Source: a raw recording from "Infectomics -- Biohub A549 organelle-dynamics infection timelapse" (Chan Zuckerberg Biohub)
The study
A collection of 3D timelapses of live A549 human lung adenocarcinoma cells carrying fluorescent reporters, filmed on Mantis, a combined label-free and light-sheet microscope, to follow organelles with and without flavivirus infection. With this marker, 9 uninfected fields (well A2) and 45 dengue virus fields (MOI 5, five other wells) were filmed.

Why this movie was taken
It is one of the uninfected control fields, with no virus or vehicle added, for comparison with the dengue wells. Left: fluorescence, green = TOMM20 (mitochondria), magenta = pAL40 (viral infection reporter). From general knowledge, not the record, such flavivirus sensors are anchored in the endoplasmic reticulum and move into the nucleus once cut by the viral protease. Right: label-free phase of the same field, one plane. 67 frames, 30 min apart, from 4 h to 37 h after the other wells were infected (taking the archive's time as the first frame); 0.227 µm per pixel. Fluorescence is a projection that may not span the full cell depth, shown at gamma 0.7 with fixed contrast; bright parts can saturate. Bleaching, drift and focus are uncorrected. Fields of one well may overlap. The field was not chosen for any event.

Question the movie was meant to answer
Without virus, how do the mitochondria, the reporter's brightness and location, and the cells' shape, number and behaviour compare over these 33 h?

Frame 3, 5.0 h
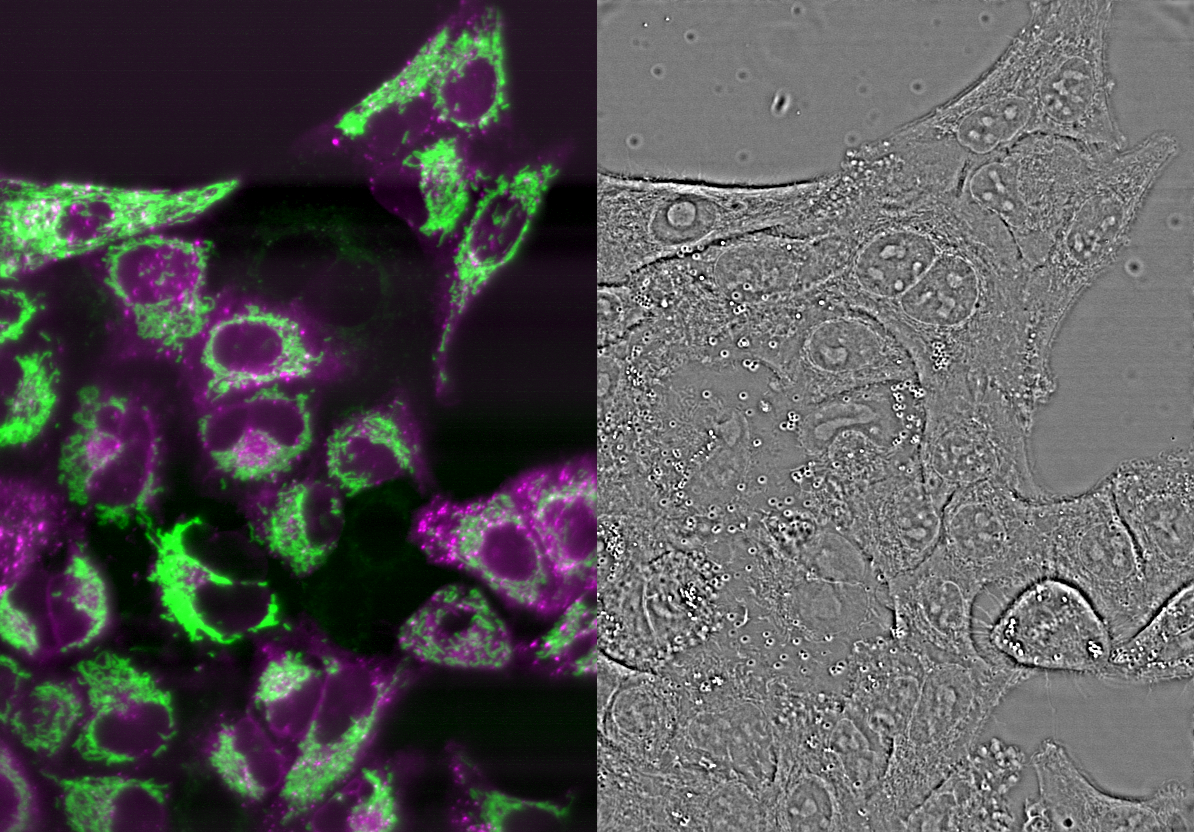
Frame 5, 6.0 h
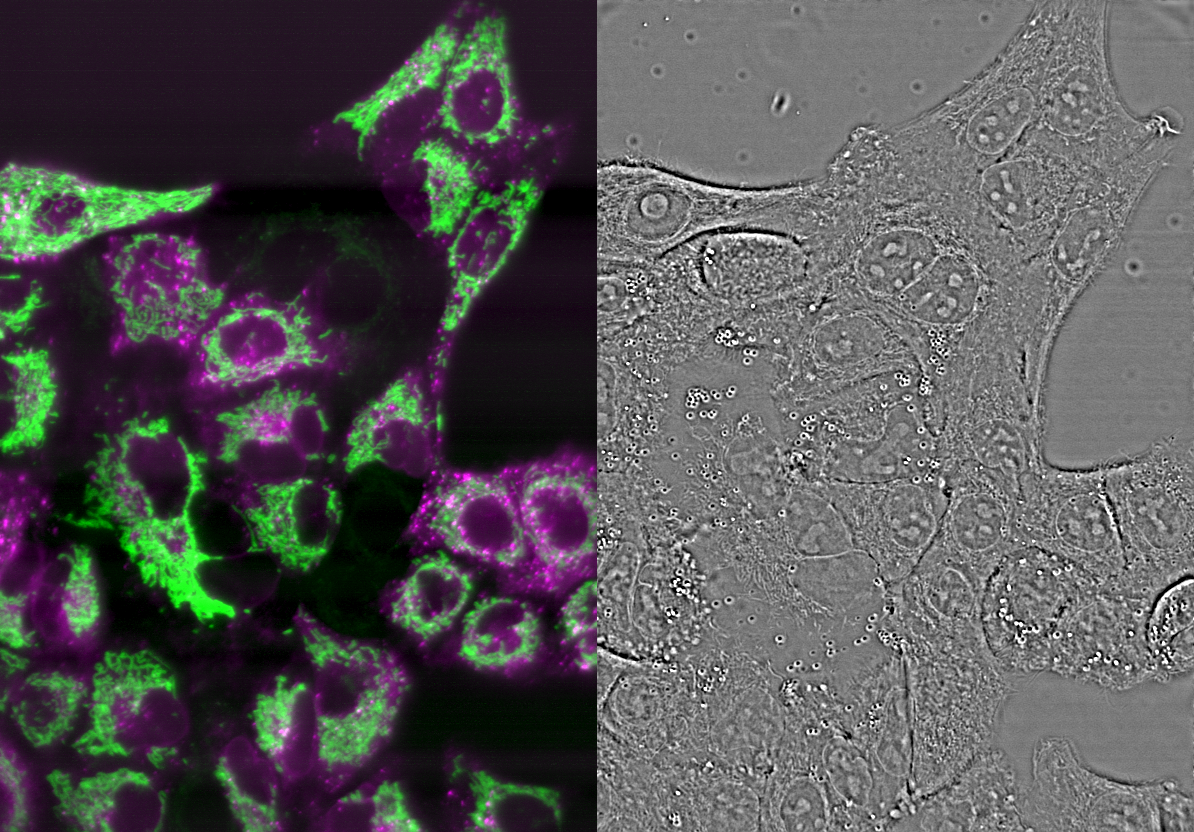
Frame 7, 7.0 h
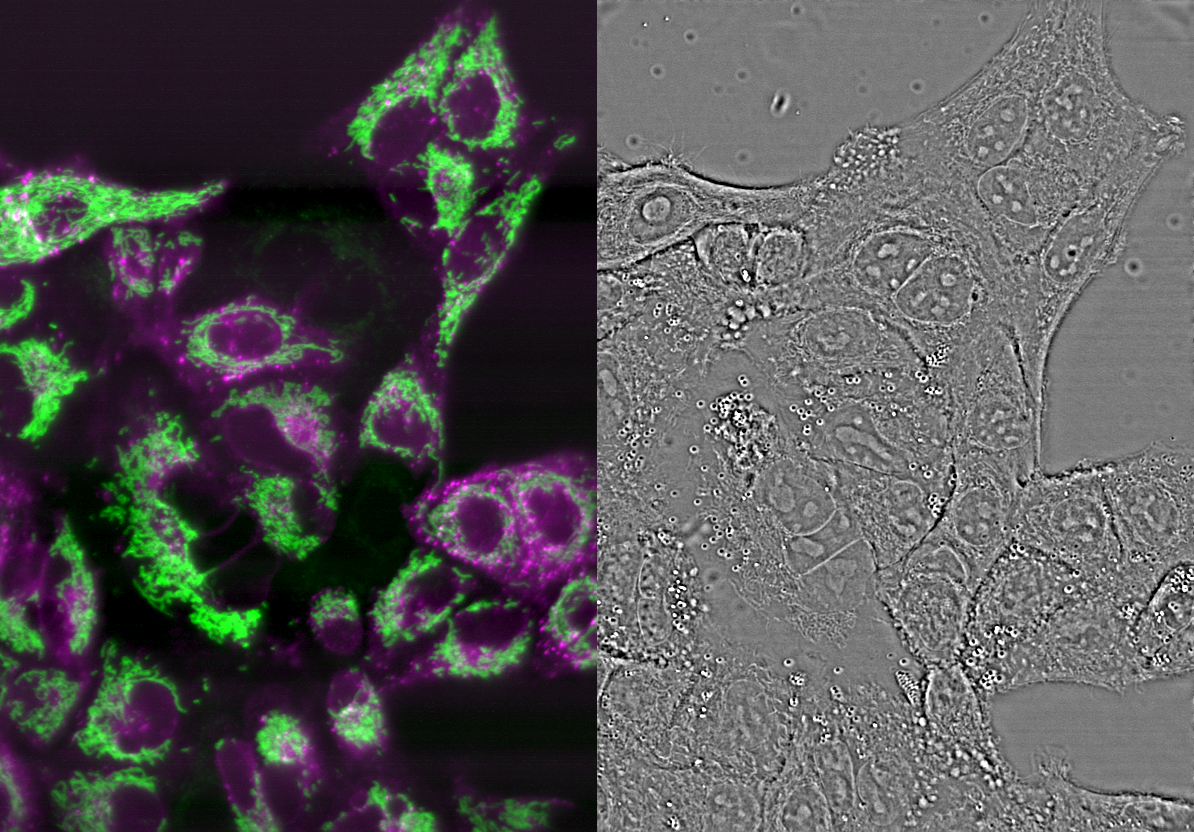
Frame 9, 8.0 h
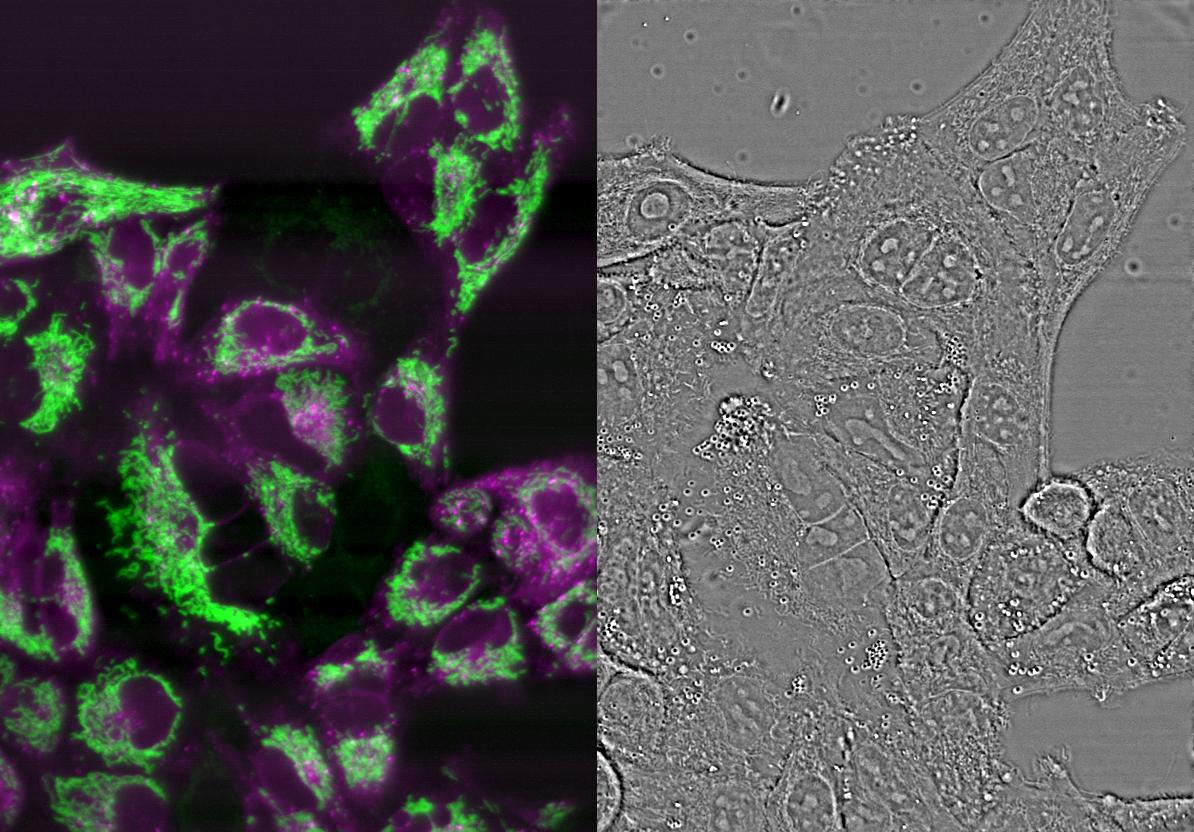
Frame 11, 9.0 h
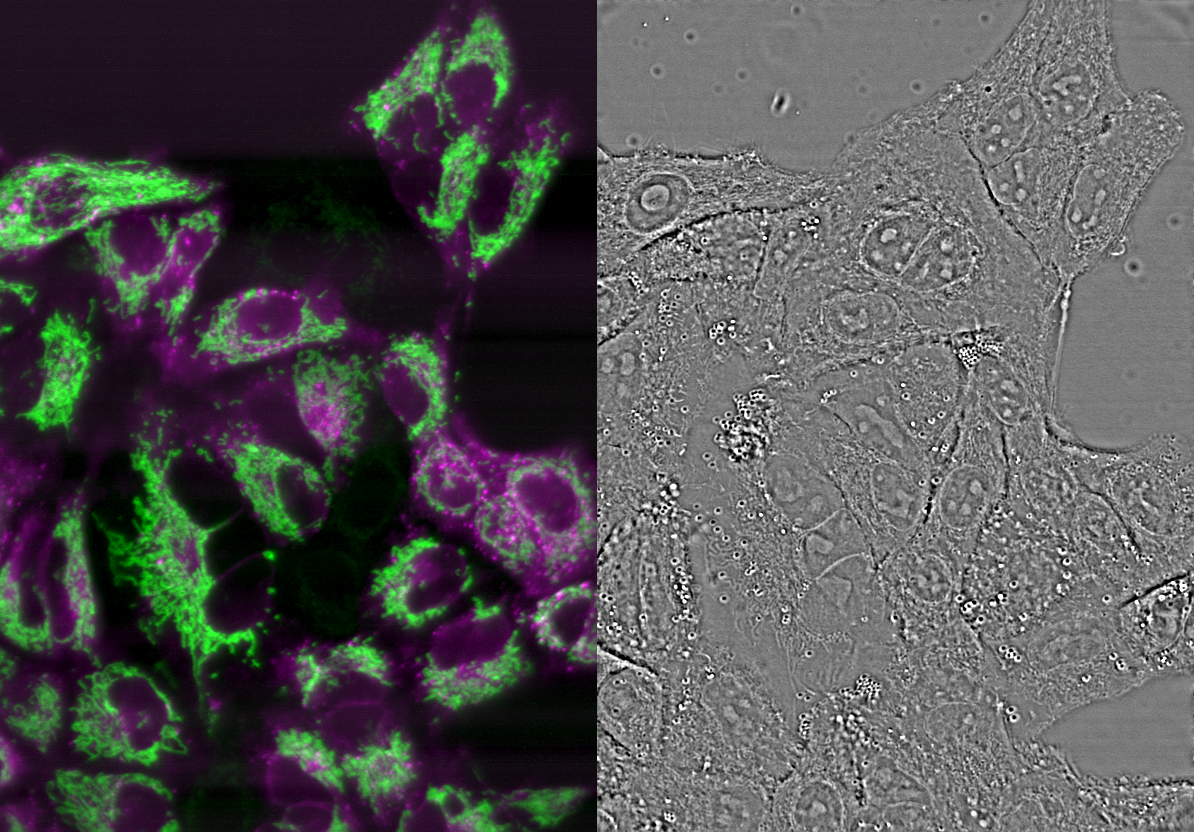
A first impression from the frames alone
Both daughters of the first division appear to re-enter mitosis about 30 h later, within 1.5-2 h of each other. Seen: the two daughters that separate at 5.5 h can be followed through the sheets as neighbours, one beside the trinucleate cell and one below it. The lower cell rounds at 35 h and has divided by 35.5 h. Its sister is a ball with a plate-like bar at 37 h. The notes describe these late mitoses without giving their ancestry. Inference: with the second-division daughter (about 25.5 h), the movie then holds up to three birth-to-mitosis times: about 25.5, 30 and at least 31.5 h. Part of the late wave would be early daughters returning, so the gap in divisions would partly reflect lineage rather than a pause caused by crowding or light. Sister cells often have correlated cycle lengths (established). The 4-6 h difference between families could be inherited or due to local crowding.

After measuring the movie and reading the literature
Two sister cells both return to division
In an untreated culture of lung cancer cells, both daughters of one early division can be followed until each enters division again, 30 and 32 hours later, which is ordinary cell-cycle behaviour and, as one pair, cannot show that sisters keep time together.

What is not shown comes first. That the sisters' timing is inherited, and that ancestry rather than crowding or light explains the gap in divisions, needs sister pairs compared with unrelated cells, followed beyond 37 h, and a less-illuminated control. None could be run here.

What is seen is one complete family. A flat cell near the right edge rounds with a chromosome plate at 5.0 h and is two cells at 5.5 h. Both daughters stay visible below the strongly magenta group. The lower one rounds at 35.0 h and has divided at 35.5 h; the upper one loses its nuclear outline at 36.5 h and is a round cell with a plate at 37.0 h, the last frame. Rounding to rounding is 30.0 and 32.0 h. Tracks in both directions stay on the same cells, with no confusion in 104 comparisons.

Other families agree in part. In five early pairs followed in two fields of one well, 5 of 10 daughters re-entered mitosis, after 25.5 to 32 h; in 1 of 5 pairs both did. The second family in this field gave the 25.5 h time, but the sister had not divided 4.5 h later, judged by phase for the last 3.5 h. The magenta family gave no second division. In field_A_2_000002 two pairs each gave one second division, at 28.5 and 32.0 h; the sisters were undivided at frame 66, which is too early a cut-off to call them discordant. Tracking there was less exact and leans on the eye. So some late mitoses, three in this movie, are second-generation.

The 2 h difference itself is uninformative. Late rounding events lie within 2 h in 9 of 21 pairs here, and a pair further apart would have run off the end of the movie. The sisters also share their surroundings.

Could processing have produced it? Rounding and the plates appear in the single-plane phase as well as in the projected fluorescence, and no frames are repeated. Projection could hide a brief overlap, but the sisters stay at least 73 px apart. The 30 min interval limits each time; the end of the movie limits which pairs are seen.

The nearest paper opened, PMC7018508, reports similar sister cycles across many cell types and the bias from finite movies; PMC6299096 measured a sister correlation of 0.73. The record says nothing of lineages. What remains is a sound lineage observation of ordinary biology, useful as a caution that late division counts mix generations.

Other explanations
1) Wrong ancestry or identity swap: about 3%. Against: tracks in both directions and 0 of 104 cross-match failures. Same data cannot exclude a rare overlap hidden by projection.
Given correct ancestry, why 2 h apart (judgement, not measured; one pair cannot decide):
2) Chance plus the end of the movie: about 45%. For: 9 of 21 pairs among my by-eye list of seven late rounding events in the main movie, and 5 of 6 in the island of field_A_2_000002, lie within 2 h (both lists contain related or possibly related cells); independent times with a 3-5 h spread would give 22-36% (calculated).
3) Shared inherited cycle length: about 45%, consistent with published sister correlations. Against tightness: the second family.
4) Shared surroundings as main cause: about 10%; the sisters stay adjacent, so not separable.
Crowding or imaging light may lengthen cycles; neither was tested, and no less-illuminated field is available. The 19 h figure for A549 is a population doubling time of vehicle controls and not directly comparable.

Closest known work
Nearest: PMC7018508 (passages opened): lineage trees of neuroblastoma and mouse stem cells; states that sister cycle lengths are similar across many cell types and shows that finite movies bias such correlations. Same phenomenon; different cells, full statistics.
PMC6299096 (passages opened): HCT116 colon cancer cells, sister intermitotic times correlate at 0.73 in 80 untreated pairs; similar fates under cisplatin not explained by proximity. Different cells.
PMC6039982 (passages opened): A549 pedigrees under a toxin, trees look symmetric between sisters; vehicle controls filmed 26 h only. Same cell line; no control sister times like these.
PMC9822260 (not opened; abstract): theory of interdivision-time correlations.
Left as new: only these few times for this dataset, no new phenomenon.

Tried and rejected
Identity swap: rejected. First tracking run: backward seeds were misplaced by the sheet label and gave a near-constant 31 px offset; discarded.
Tracking in field_A_2_000002 was weaker: pair A's right cell had a forward-backward disagreement up to 52.5 px and a lowest score of 0.61, and ended 52 px from my eye estimate; pair B's upper cell ended 77 px from it (my estimate was misread from the sheet). The overlay shows the markers on the intended cells, so these identities rest on eye plus overlay.
Two bright-green neighbours there rounded at about frames 59 and 63, but were born before filming, so are not a known pair. Two further early pairs there (daughters at frames 4 and 7) were not followed rigorously; no second division was noticed, and one cell moved out of view.
Field_A_2_000001 (pairs at frame 3) and field_A_2_001000/002000 (births at frames 6, 17, 24): no second division assigned, not followed frame by frame.
Not run: sister-versus-unrelated comparison (too few complete cycles), tests of crowding and light, tracking in the 3D stacks (not available). Dengue wells not opened.

